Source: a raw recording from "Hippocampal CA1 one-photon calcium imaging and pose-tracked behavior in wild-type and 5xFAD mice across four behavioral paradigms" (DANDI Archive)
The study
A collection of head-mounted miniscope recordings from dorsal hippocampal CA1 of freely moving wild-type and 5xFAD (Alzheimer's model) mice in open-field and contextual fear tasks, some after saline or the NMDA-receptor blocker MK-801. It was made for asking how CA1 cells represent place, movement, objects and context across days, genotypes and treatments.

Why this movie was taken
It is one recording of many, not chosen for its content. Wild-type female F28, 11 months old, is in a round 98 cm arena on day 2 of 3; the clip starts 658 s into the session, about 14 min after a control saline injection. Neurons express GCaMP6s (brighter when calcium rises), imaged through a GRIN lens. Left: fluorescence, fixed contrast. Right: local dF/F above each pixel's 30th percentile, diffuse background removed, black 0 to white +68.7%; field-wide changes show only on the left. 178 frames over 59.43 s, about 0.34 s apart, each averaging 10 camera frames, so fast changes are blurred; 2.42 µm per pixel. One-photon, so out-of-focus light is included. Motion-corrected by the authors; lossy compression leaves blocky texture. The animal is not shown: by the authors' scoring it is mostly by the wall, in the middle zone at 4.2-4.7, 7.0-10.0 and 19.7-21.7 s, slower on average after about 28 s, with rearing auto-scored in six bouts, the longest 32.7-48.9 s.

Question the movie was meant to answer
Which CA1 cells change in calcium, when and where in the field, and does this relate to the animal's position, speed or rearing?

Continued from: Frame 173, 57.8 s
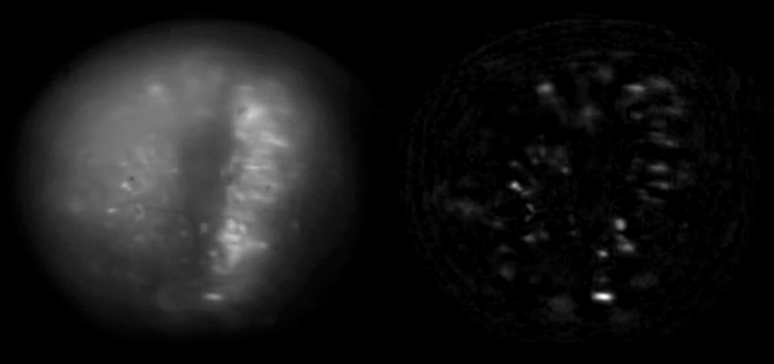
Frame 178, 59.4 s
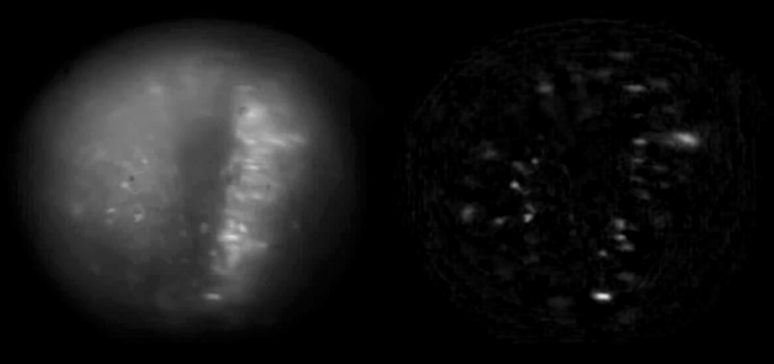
CA1 is still replacing active cells as the clip ends, with no scored middle-zone visit. At the outer edge of the upper strip, a broad source emerges by 58.4 s and climbs for about a second, probably through repeated spiking, with a fainter tail toward the gap. It sits where the bright streak of 5-11 s lay, so probably the same cells fired again, this time without rearing or a zone visit. A gap-edge cell in line with the tail switches on only at 59.4 s, so it is probably a separate cell with its own burst.

Across the gap, the thin Y dims until about 58.8 s, then a compact lobe brightens at its lower end through 59.4 s: either renewed firing in a soma or an overlapping neighbour. Farther out, diffuse haze gives way to a rounded source by 58.4 s. The foot source peaks near 58.4 s and has begun to fade, as have the outer mid-strip sources and soft patches above the gap.

Across the minute, a few cells repeat, but no stable group marks middle zone or rearing. Total activity was lower once the mouse slowed, though one slow trend cannot prove a speed effect. Without the animal's track, finer place tuning remains untested.

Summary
CA1 pyramidal cells fire sparsely under excitatory input and local inhibition. Their spikes admit calcium, which GCaMP6s reports with a lag of a second or more. Over this minute, activity passed continually between small sets of cells. The cells active at 0 s faded by about 5 s as others joined one by one. During the 7.0-10.0 s middle-zone visit, an upper gap-edge cell rose; the same cell rose again from about 19.1 s, and close neighbours prolonged the signal after both visits. A chain of sources lit across the gap at 16.8 s. Total activity followed a slower course. Tissue-wide fluorescence peaked at 14.1 s, fell by about a quarter to a low at 33-49 s, then rose 11% by 51.0 s. Sites clearly above baseline fell from about 21 before 28 s to 9 during the long rearing bout. Fast onset with decay over 2.5-5 s fits bursts followed by calcium clearance. The brightest cells reach the recording's ceiling, so their flat peaks alone do not show continued spiking.

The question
Partly. The movie clearly shows which sources change, when and where: scattered sites on both sides of the gap (compare 0.0, 13.4, 20.5, 43.0 and 59.4 s). Links to behaviour remain unproven. Speed has the best overall case: the glow and the number of active sites are lower once the mouse slows, and the glow lifts when it moves at 50-52 s. In other work, more CA1 cells prefer high than low mobility (PMC9744181). But activity stayed high at 16-18 s while the mouse was slow, began falling while it ran at 13 cm/s, and fell early in clips of two nearly still control mice. Single cells kept switching on at rest, so slowing did not silence CA1. The best position candidate is the upper gap-edge cell (8.4 and 19.5 s), but its first rise also fell in a rearing bout and its second began before entry. Other repeats came by the wall: one low-strip cell at 26.2 and 50.4 s, one outer upper-strip source at 5-11 and 59.4 s. Cells started no more often after the onsets of the five shorter rearing bouts than at random times before 28 s. The 16 s bout is auto-scored and nearly motionless, so it may be a resting posture. No track is available to separate position, speed, rearing and chance.

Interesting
1. Neighbouring or distant sources often start together, then part (15.4, 20.8 and 26.2 s). Shared input followed by different local inhibition or excitability could explain this. The shared starts are moderately certain, the cause is not. Test with demixed traces over the full session against time-shuffled data, then by silencing CA3 or interneurons.

2. The whole field brightens and dims together (14.1, 29-33 and 49-51 s), even in the gap. Summed neuropil and out-of-focus firing is likely, but blood flow or brain movement could add to it. The changes are certain, their cause is not. Recording a calcium-insensitive reference wavelength alongside speed would separate these.

3. Chains, forks and thin lines light up beside soma-like spots (16.8, 21.5 and 54.4 s), and the strip shows broad crosswise streaks while sources across the gap are smaller and sharper. The thin shapes could be dendrites or overlapping cells, and the lens may view the cell layer obliquely. Confidence is low at this resolution. Two-photon imaging of sparsely labelled cells, with histology below the lens, would test both and identify the gap.

